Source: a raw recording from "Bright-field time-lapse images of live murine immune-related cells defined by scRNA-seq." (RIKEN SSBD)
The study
The depositors filmed single live mouse cells in bright field, then isolated each with an automated cell picker and profiled it by single-cell RNA sequencing, which gave its type. One set covers three cell lines (T cell, leukemia, hematopoietic progenitor); the other covers primary peripheral blood mononuclear cells (CD4+ T, CD8+ T and B cells).

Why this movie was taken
It is one of many recordings in the blood-cell set, each pairing a cell's appearance over time with its sequencing-defined type. This cell was typed as a primary CD4+ T cell. Greyscale transmitted light, Nikon Ti2-E inverted microscope, 20x objective, one focal plane; there is no fluorescent marker, and brightness is optical contrast that depends on focus. 30 frames, 1 min apart, 0 to 29 min. The field is a 32 x 32 µm crop, enlarged 4x to 0.08 µm per pixel, with fixed contrast and no frames dropped or averaged. The crop appears to be re-centred on the cell in each frame (inferred), so travel across the dish cannot be read. No treatment or stimulus is recorded; medium, temperature and substrate are unknown.

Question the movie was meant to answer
What do the shape, outline and internal contrast of this cell do, if anything, over 29 minutes?

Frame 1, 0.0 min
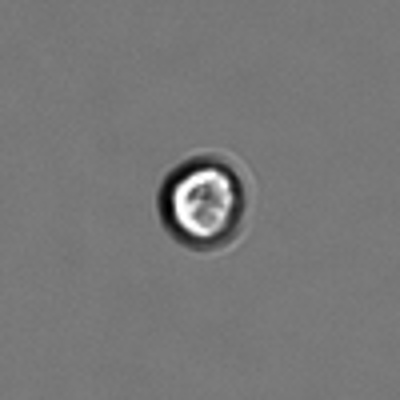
This primary mouse CD4+ T cell is alone in its field and looks like a resting lymphocyte: small, compact and nearly round, about 7 by 8 µm to the outer edge of its dark rim, with no lamellipodium, uropod or bleb visible. In such cells a nucleus packed with condensed chromatin fills most of the volume, leaving a thin shell of cytoplasm with a few mitochondria. Under the membrane, a cortex of actin and myosin II holds the cell round, while microvilli too fine to resolve here store spare membrane. In blood, this form suits circulation; chemokine or integrin signals can break the symmetry within minutes, driving actin protrusion at the front and myosin contraction at the rear.

The cell is not perfectly spherical: its bright interior is slightly elongated and angular, which may reflect uneven cortical tension, an indented nucleus or a tilted view. The two darker patches inside, separated by a brighter band, probably come from chromatin, nuclear folds or organelles, but unlabelled contrast at one focal plane cannot tell these apart.

With no recorded stimulus, the movie asks whether the cell holds this shape, ruffles, polarises or deteriorates. The crisp, continuous outline gives no sign of lysis, though one frame cannot establish health or activity.

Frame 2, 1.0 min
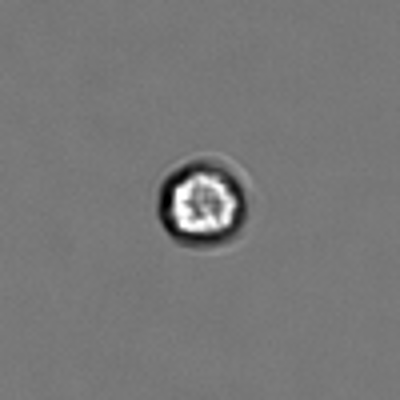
The T cell becomes slightly rounder within one minute. Its longer axis shortens from about 7.8 to 7.5 µm while its width stays near 7.1 µm, and its projected area falls by only about 4 percent, so this is a small change in outline. The change inside is clearer: the border of its bright interior has gone from a smooth, slanted oval to a polygon with small corners and one flattened side, and the two dark patches have given way to an irregular central dark area.

A living lymphocyte could do this by redistributing cortical tension: actin turns over within tens of seconds, and myosin II can pull in one region while another relaxes, with the nucleus shifting beneath. A loosely attached, slightly elongated cell could also simply roll and show a different face, which would explain why interior and outline changed together. A small focus change may add to the difference. The slightly smaller projected area therefore does not establish volume loss. The cell has no protruding front or trailing uropod, so this is reshaping or reorientation without visible polarisation.

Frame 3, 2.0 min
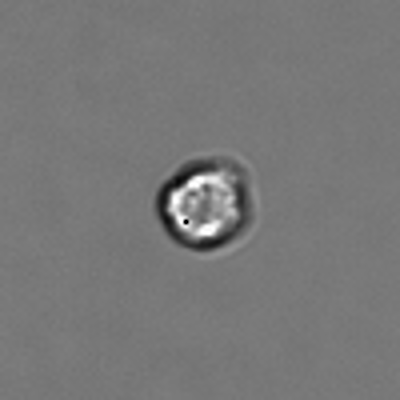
The T cell now breaks its round symmetry, with a broad, shallow bulge on one side about 0.7 µm beyond its earlier contour. The outline widens from about 7.5 to nearly 8.2 µm, with slight indentations flanking the bulge. There the dark rim turns palest, suggesting a thinner, organelle-poor margin. The rim pales to a lesser degree all round and the projected area rises by about 12 percent, so the cell may also have flattened or shifted in focus. Neither of those would make so local a bulge, and rolling alone now looks less likely, although a tilted cell could contribute.

Two mechanisms fit: Arp2/3-driven actin growth could push out a small ruffle, or myosin-generated pressure could inflate a bleb where the cortex has weakened. Blebs in other cells expand for about 10 to 30 s and retract over a minute or two [PMC4632591], so persistence would favour a ruffle or early front. No uropod is visible, so polarisation is not established.

The interior is less bright and more mottled, perhaps through nuclear shift or flattening. The sharp black dot is about one camera pixel wide and probably a pixel artefact, not a granule.

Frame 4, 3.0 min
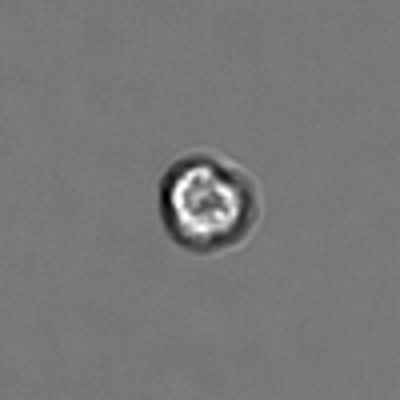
The T cell keeps a protruding margin on the same general side, but has reshaped it. The bulge of a minute ago has sunk about 0.8 µm into a notch, and a broader, pale crescent now extends up to about 0.8 µm beyond the dark edge of the cell body, next to that site and reaching further round the perimeter. The opposite side stays smooth, so the asymmetry persists without a uropod.

The low contrast suggests a thin, organelle-poor fringe. Actin-driven ruffling along the edge would explain the lateral shift and is now slightly favoured. However, one bleb could have retracted while another formed beside it, or the cell could have turned, and one-minute sampling cannot separate these.

The bright interior covers about the same area but is more ring-like around an irregular dark centre, perhaps because the nucleus and cytoplasm shifted or the cell's height in focus changed. The black dot is gone, supporting the pixel-artefact reading.

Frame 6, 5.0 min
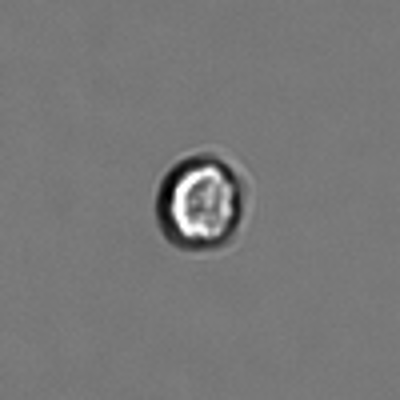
The T cell withdraws its side margin and draws its body in, ending this first episode of protrusion. By 4 min the notch has smoothed out and the pale crescent sits lower on that flank, still about 0.6 to 0.8 µm wide. By 5 min the crescent has gone: the grey border there is as narrow as it was at 0 and 1 min. A faint outer arc remains beside the former notch, but it was already there before the cell bulged, so it is probably mostly optical halo. The outline narrows from about 7.8 to 7 µm, leaving the cell slightly elongated, about 8 µm long, across the axis of protrusion.

A margin visible at 2, 3 and 4 min outlives a typical single bleb and moves along the edge, so a wandering actin-driven ruffle is probably the better reading, though successive blebs remain possible. Myosin II contraction could pull in the margin and narrow the body, but the darker rim also fits a rounder cell or a focus change. The interior bright band is thickest opposite the former crescent, perhaps because the nucleus or cell tilt has shifted. Without a uropod or steady extension, the cell has not established a front.

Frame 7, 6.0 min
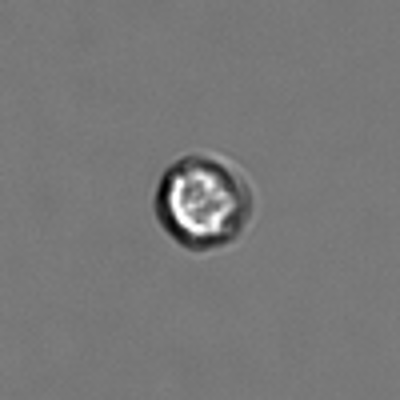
The T cell pushes its margin out again on the same side, beginning a second episode one minute after the first was withdrawn. A grey cap with a clear rounded edge now stands about 0.7 to 1 µm beyond the dark edge of the body, where the border was narrow at 5 min, and the outline there has moved out by about 0.6 µm. Cytoplasm or folded membrane may be filling a new bleb, or a ruffle may have risen into focus.

Beside the cap, the bright interior has pulled inward to leave a dark, textured notch, and a smaller gap has opened in the bright band on the far flank. The nucleus may have shifted or been indented, with cytoplasm and organelles filling the space, although cell tilt could also contribute. The opposite side has become more angular, consistent with uneven cortical tension.

Activity returning to one side after a pause hints at a repeatedly active cortical region, but the smooth cap keeps blebbing possible. With no uropod or advancing edge, stable polarity is still not shown.

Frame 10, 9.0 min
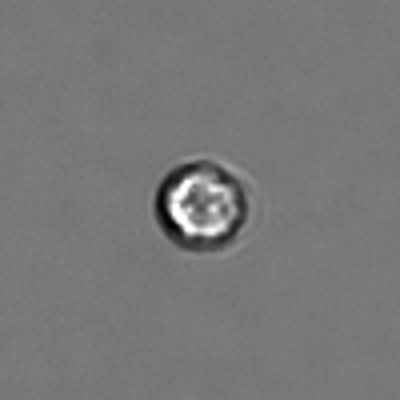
The T cell takes its side cap back into the body instead of building a front from it, ending the second episode. By 7 min the bright interior has bulged toward the cap, with a dark rim around it and an indentation at its lower edge. By 8 min the cap has merged into a broader, smoother contour with a pale rim. By 9 min the body is nearly circular, about 7.5 µm across, with a darker rim and a projected area about 9 percent smaller.

Cytoplasm flowing into a bleb, followed by rebuilding and contraction of its actomyosin cortex, would explain the filling of the cap. A ruffle folding back would too. The margin again lasted two to three minutes, whereas blebs in Arp3-depleted T cells expand in about 19 s and retract in about 32 s [PMC7028084], so a single bleb would have to be unusually slow. The grey border on that flank is now as narrow as at 0 min, so the very faint arc farther out is probably mostly optical halo.

The interior changes from a strong ring to a mottled, paler pattern at 8 min and back, probably through nuclear shift or cell tilt. The cell may also have flattened and rounded up again, or shifted in focus. Its recovery of a round, continuous outline argues for reversible cortical activity, without lasting polarity so far.

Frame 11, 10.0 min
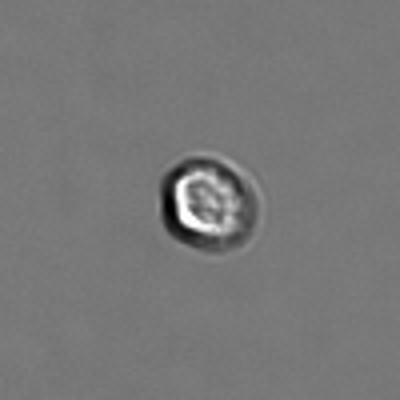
The T cell pushes cytoplasm or membrane back out on its active flank, so the rounding at 9 min was a brief pause before a third episode. A smooth, grey crescent about 1 µm wide now lies outside a dark arc that probably marks the former body edge. It reaches round toward the adjacent pole and lies mostly beside the faint outer arc, not within it, so the crescent does not show that the arc was a fringe.

The cell is elongated toward the crescent, with its longest dimension about 8.4 µm and its width near 7.1 µm. The bright interior sits slightly nearer the opposite side, where the rim stays dark and sharp. The nucleus and organelles may have been left behind as clearer cytoplasm filled the margin, though tilt could give a similar offset.

An arc inside a smooth bulge fits a bleb lifting off its old cortex, but a thin actin-filled lamella over the body edge could look alike. Repeated protrusion on one side strengthens the case for a biased cortex, although no uropod has formed.

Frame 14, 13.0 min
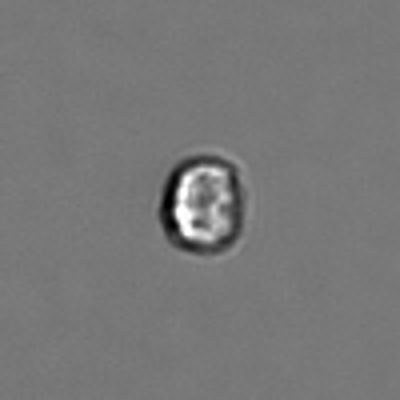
The T cell withdraws its latest protrusion over about three minutes, completing a third episode of bulging and retraction on the same flank. The grey crescent thins at 11 and 12 min, leaving only a faint fringe by 13 min, while the flank behind it flattens. A new actin cortex contracted by myosin II could pull back a bleb this way, but three minutes is slow for that: bleb retraction takes one to two minutes in general descriptions [PMC4632591] and about half a minute in Arp3-depleted T cells [PMC7028084]. A slowly collapsing lamella or several small blebs would fit the pace better.

The cell also tapers to a blunt point beside the active flank at 11 min and loses it by 12 min, probably through uneven cortical tension. It ends elongated across the protrusion axis, about 8.2 by 7 µm, much as it did at 5 min, which argues against a growing front.

Two dark interior patches separated by a brighter band resemble the 0 min view, so nuclear shape or cell turning may contribute. The outline stays intact, with no uropod.

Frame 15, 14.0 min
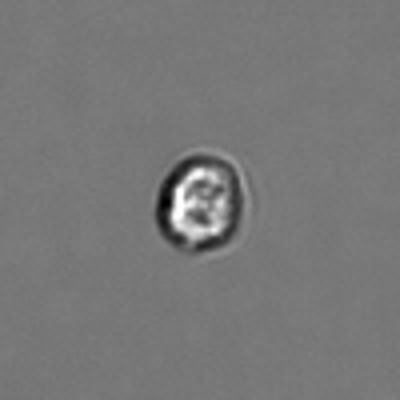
The T cell largely holds its shape for a minute after the third retraction. Its length stays near 8.1 µm and its width near 7 µm, and the outline shifts by no more than about 0.3 µm anywhere, one of the smallest changes so far. The active flank, flattened at 13 min, curves outward by about 0.2 µm at most, which slight easing of myosin II tension or a small roll could explain. A very faint arc still lies about 1 µm outside the flank, probably mostly optical halo, and no fourth bulge has formed.

The dark rim has also opened in a small gap roughly a quarter turn from the active flank, where bright interior nearly reaches the edge. A locally thin cortex or membrane fold could produce this. The outer contour there is blurred but barely displaced, so it is not yet a bleb or evidence of rupture. The dark interior patches have rearranged and the indentation behind the active flank has filled, probably through nuclear or organelle movement, or cell turning.

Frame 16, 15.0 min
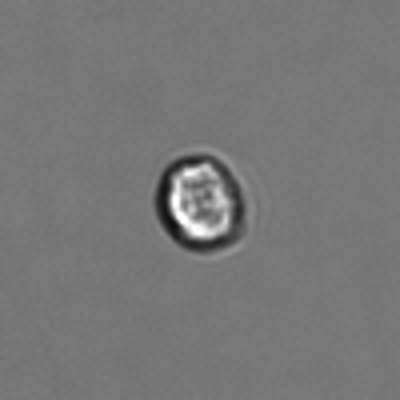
The T cell seals the gap in its dark rim within a minute and begins a small swelling at one end of its active flank. The rim is again continuous where bright interior had nearly reached the edge, and no bulge grew there. The gap was therefore probably a passing membrane fold, a brief cortical thinning that actin refilled, or a view lost as the cell turned; it did not lead to a bleb or rupture.

On the active flank, one part has flattened while the adjoining shoulder bulges by roughly half a micrometre or less, with a softer grey rim. This could be another bleb or ruffle starting, but it is too small to call a new cycle. The cell stays about 7.1 by 8.3 µm while its long axis swings by about 40 degrees. The earlier outline turned through that angle matches the new one well, so the cell may simply have turned in place, although squeezing along a different axis would look similar. The two dark interior patches have broken into a finer mottle, through turning or nuclear or organelle movement. The faint outer arc persists about 1 µm away.

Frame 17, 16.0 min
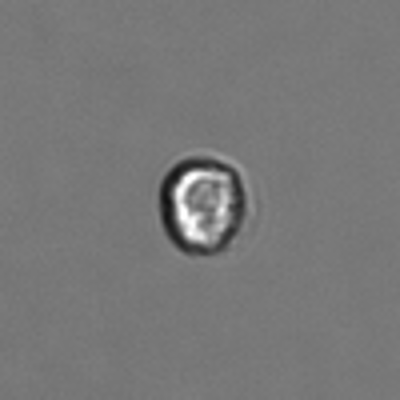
The T cell takes back the small shoulder swelling within a minute, so no new cycle of protrusion grew from it. The swollen end of the active flank is now nearly straight with a darker rim, while the previously flattened end has filled out into a blunt corner. Myosin II contraction at one end, with cortical relaxation or cytoplasm displaced toward the other, would explain this reversal. The long axis has also swung back by about 25 degrees, so turning remains possible, but the new corner has a sharp dark rim rather than the swelling's soft grey one, so it does not look like the same structure carried round.

The body stays about 7 by 8 µm, so tension appears to be redistributed without an overall squeeze. The interior mottle has become a larger oval grey area, partly ringed by the bright band, and a smaller dark patch. This may be the nucleus seen at a new angle or with a fold, though focus could contribute. The faint arc remains, and neither a front nor a uropod has formed.

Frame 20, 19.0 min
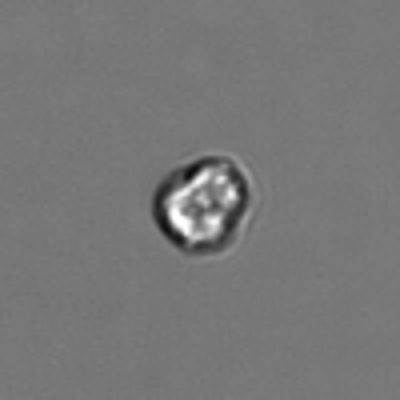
The T cell spreads its reshaping beyond the usual active flank. At 17 min its bright interior draws back from one pole, next to that flank, leaving a grey cap about 1 µm deep inside a still-rounded outline. By 18 min the interior has refilled the pole, which tapers to a blunt point between two straightened sides. Cytoplasm flowing into a small bleb before cortical contraction would fit, as would a change of tilt.

By 19 min the point is gone and the cell lies obliquely elongated, about 8.3 by 7.4 µm, with its long axis swung well away from the flank-parallel direction. Its active flank is flat to slightly concave, and the opposite side has a shallow dent with a soft grey rim; across these two sides the cell measures about 7.2 µm. Myosin II tension on both sides could squeeze this slight waist, though an indented nucleus or a roll could also produce it. The interior has broken into several bright and dark patches.

Activity on the formerly quiet side weakens my case for a single biased cortical region. The outline remains continuous, and no front or uropod is established.

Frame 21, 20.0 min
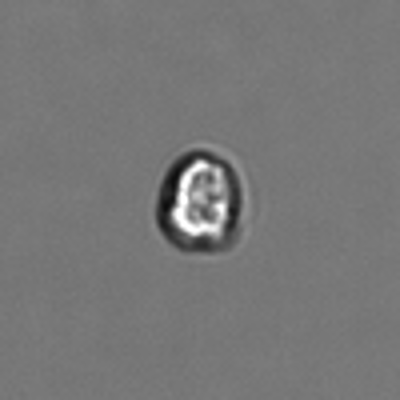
The T cell loses its slight waist within a minute and takes an egg-like form, about 8.5 by 7 µm, its most elongated shape so far, with one narrower pole and a broad, flattened opposite end. Both flanks now bow gently outward, so any squeeze that made the dents was brief, as expected if myosin II tension eases and cytoplasm refills the sides. The long axis has also swung by about 40 degrees back to the flank-parallel direction, and the interior changed with it, so the cell may simply have turned.

At the flattened end the bright interior has drawn back roughly 1 to 1.5 µm, leaving grey cytoplasm with a dark notch, and the corner next to the active flank has a soft, pale rim. This may be a small bleb or ruffle, or an organelle-rich pocket beside an indented nucleus. The interior is narrower and ringed again around several dark patches; the thicker rim suggests a steeper edge or a focus change. This taper does not yet amount to a front and uropod.

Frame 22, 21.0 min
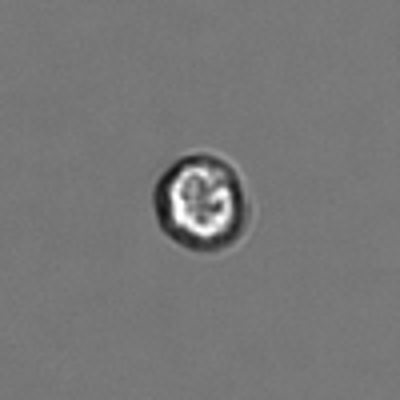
The T cell rounds up again, drawing its egg shape in from about 8.5 by 7 µm to about 8.1 by 7.3 µm. The flattened end now bows smoothly outward, its dark notch has gone, and the soft corner beside the active flank has regained a dark, continuous rim. If that corner was a small bleb or ruffle, the cortex retracted it within a minute. Cytoplasm or the nucleus moving back into that end, as myosin II tension evened out, would fit, though a small roll could hide the same features.

The bright interior band has meanwhile opened near the opposite pole, on the active-flank side, where a grey wedge reaches inward under an undisturbed outline. This suggests a nuclear fold or organelle pocket turning into view rather than a protrusion.

On the active flank, a faint grey strip separates the rim from the outer arc. The border there has widened from about 0.2 to 0.4 µm in a minute, which hints at a thin fringe. Its position alone is no evidence, because the optical halo is uneven around this cell. No advancing front or uropod has formed.

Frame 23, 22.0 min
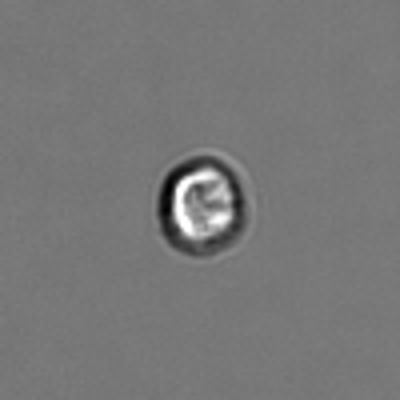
The T cell keeps almost the same outline, about 8.2 by 7.3 µm, with changes in length and width too small to read, so the clearer event is internal. The grey wedge near one pole has largely filled, and the bright band now dims instead at the middle of the active flank, where a dark streak reaches the rim. The dark patch that lay just inside this band may have opened outward, or the nuclear fold or organelle pocket may have turned along the flank. The intact outline there supports an internal feature, not a protrusion.

At the opposite pole, the bright interior has drawn back, leaving a textured grey cap about 1.5 µm deep. Cytoplasm or organelles may have collected there as the nucleus shifted, though tilt could look alike.

The distinct strip along the active flank has blended into a smoother, narrower border, so any thin fringe there was small and brief.

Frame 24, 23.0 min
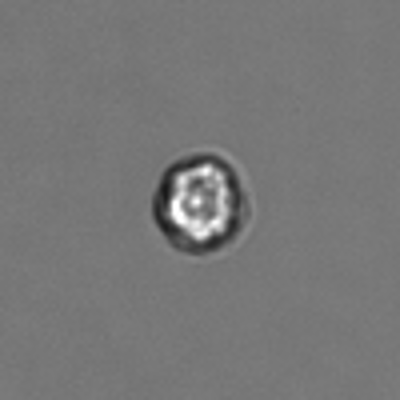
The T cell broadens and shows thin margins on two opposite sides at once. On the active flank, a grey crescent about 0.6 to 1 µm wide lies outside the dark rim, with its own curved edge over only part of the flank. Across the cell, the formerly quiet side gains a low shoulder, pushed out by about 0.2 µm, with a dark arc inside that may mark the earlier body edge. Small blebs or ruffles would both fit. The whole rim is also paler and the projected area slightly larger, so a flatter cell or a focus shift may help reveal both margins. If both are real, activity on two sides argues against a single biased cortical site or an emerging front. The local crescent also makes a real fringe more likely than I allowed at 22 min.

The dark streak reaching the active flank has gone, and the bright band is an angular ring again, now around a bright central spot. The nucleus or organelles may have shifted, or the cell rolled; the spot could be light focused between folds. The grey polar cap now lies mainly toward the quiet side, while the body measures about 8.2 by 7.5 µm.

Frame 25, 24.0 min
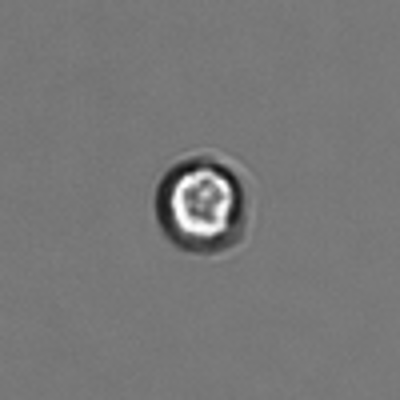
The T cell draws in its margins and gathers its interior, keeping one soft corner beside the active flank. The quiet-side shoulder has been withdrawn within a minute, leaving a smooth, dark rim, a pace that suits either a small bleb or a ruffle. The bright interior shortens from about 6 to 5.3 µm and becomes a compact ring, while the dark rim thickens and the projected area falls by about 4 percent. Evenly restored myosin II tension could round the body this way, but a taller cell or a focus shift would look similar, so volume loss cannot be inferred.

The local crescent on the active flank has gone. A grey, blunt corner about 0.7 to 1.2 µm wide now fills the junction between that flank and the adjacent pole, probably displaced cytoplasm or a small bleb. Farther along the flank, the faint outer edge runs fairly straight and stands off the rounded rim. A thin lamella or membrane fold could produce this, but an outer arc has lain in this sector since the first frame, so a largely optical origin is at least as likely. No uropod accompanies it.

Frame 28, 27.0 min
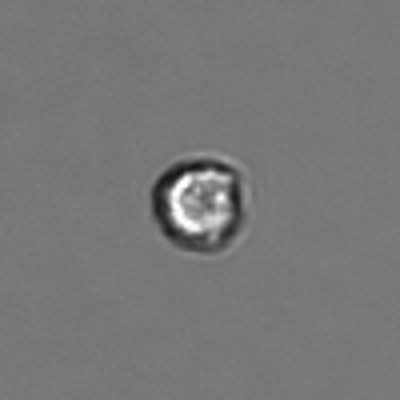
The T cell withdraws most of the blunt corner beside its active flank within a minute, then keeps redistributing its shape. It tightens to about 7.6 by 7.2 µm at 26 min, with both poles tapering and bright interior refilling the lower-contrast polar cap. By 27 min it has broadened to about 7.8 by 7.6 µm, nearly as wide as it is long; the tapers have softened, the active flank has straightened, and the opposite side has become a blunt angle. Shifting myosin II tension with displaced cytoplasm would fit. The rim darkens as the cell tightens and pales as it broadens, so a change in cell height or focus may contribute, as may turning.

The interior ring stays thick on the quiet side but breaks up toward the active flank, and a short bright streak reaches toward the rim at the formerly capped pole. This may be a nuclear fold or a gap between organelles; the intact contour gives no sign of rupture.

The straight outer edge seen at 24 min does not last, and the faint arc mostly follows the rim again, which weakens the case for a persistent lamella. It does span a shallow dent at 26 min, so a thin fringe remains possible. No uropod or advancing front has formed.

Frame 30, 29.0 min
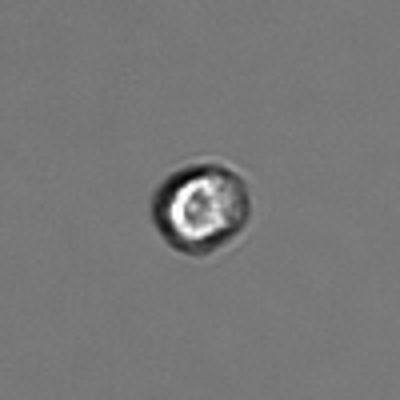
The T cell ends the movie by shifting its contents away from the active flank. At 28 min it is still compact, with a dark rim around a mostly closed bright ring, and the short polar streak has gone, supporting a passing nuclear fold or organelle gap. By 29 min the bright interior withdraws from the flank, leaving a mottled grey cap nearly 2 µm deep under a thinner rim. The flank bows outward by about 0.3 µm and the opposite pole extends into a blunt point, so the cell widens from about 7.3 to 8 µm along this axis while its projected area hardly changes. Cytoplasm and perhaps organelles may have flowed into a broad bleb as the nucleus shifted away; a thick ruffle or a turn could look similar. Unlike the crescent at 10 min, this cap lies inside the dark rim. The blunt point, probably from uneven cortical tension, is not a uropod.

Whether this cap retracts is unseen. Over 29 minutes the cell repeatedly changes shape and recovers an intact outline, favouring a living, dynamic cortex. The larger protrusions favour one flank without being confined to it, although uneven optical contrast makes margins on that side easier to see, and no stable front is established.

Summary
A resting CD4+ T cell is held round by a cortex of actin and myosin II around a large nucleus, and local changes in cortical tension or actin growth can deform it within a minute. This cell starts compact, about 7 by 8 µm, and then reshapes almost continually. A grey margin appears on one flank at 2 min, moves along it and is gone by 5 min. A second forms there at 6 min and merges with the body by 9 min. A third at 10 min is withdrawn, apart from a faint fringe, by 13 min. Between 13 and 16 min the cell makes only small adjustments and may turn in place. Both poles and the opposite flank then join in, with a slight waist at 19 min, an egg shape at 20 min and rounding by 21 min. Small margins appear on two sides at 23 min, and at 29 min a broad cap fills one flank as the bright interior lies toward the opposite side. Pressure-driven blebs or actin ruffles could produce these cycles, and cell turning probably contributes to some views. No lasting front or uropod forms.

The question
The movie answers the descriptive question clearly and the mechanistic one only partly. The T cell stays about 6.9 to 8.6 µm across and 41 to 48 µm² in projected area. Its outline remains continuous but alternates between round, angular and locally protruding (0, 6, 10, 13, 19, 21 and 29 min). Its internal contrast rearranges between nearly every pair of frames, from two dark patches to mottles, open rings and an off-centre ring (0, 15, 21 and 29 min). Larger outlines usually come with a paler rim, so part of the size change is probably a change in cell height or focus. The local margins at 2, 6 and 10 min are the best evidence for real deformation. Single-plane, one-minute imaging cannot separate bleb from ruffle, or nuclear movement from rolling and focus change, and the re-centred crop hides migration. Three other CD4+ T cells in this set also stay mostly near-round, until one meets a neighbour, whereas a CD8+ T cell stretches to about twice its width with broad protrusions. The present cell is therefore not unusual among these few, but too few were compared to define CD4+ behaviour.

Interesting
1. Three margins recur on one flank, each seen for about three frames (2–4, 6–8 and 10–12 min), with a narrow border between them. This could reflect a weak or actin-rich cortical site, or a contact with the substrate. Blebs in Arp3-depleted T cells expand and retract in under a minute, and control T cells in that study did not bleb [PMC7028084], so slow ruffles or serial blebs may fit better than single blebs. Confidence is moderate for the repeats and low for the site. The pale outer arc is brightest in much the same field direction in other cells of the set, so uneven optics make that side's margins easier to see. Imaging F-actin, myosin II and membrane in 3D, with the dish rotated, would test this.

2. The bright interior tends to lie slightly away from a margin (6, 10 and 29 min), its centre shifting by roughly 0.1 to 0.3 µm. Cytoplasm may enter the margin while the nucleus stays behind. Confidence is low to moderate, because tilt looks similar. A DNA dye with a cytoplasmic marker, imaged in z-stacks, would decide.

3. Some disturbances resolve within a minute, such as the rim gap at 14 min and the low shoulder at 23 min, suggesting rapid cortical repair or retraction. Confidence is low for both, because turning or focus could hide either. Imaging every 1–2 s while inhibiting Arp2/3 or myosin II separately would distinguish ruffling from blebbing.

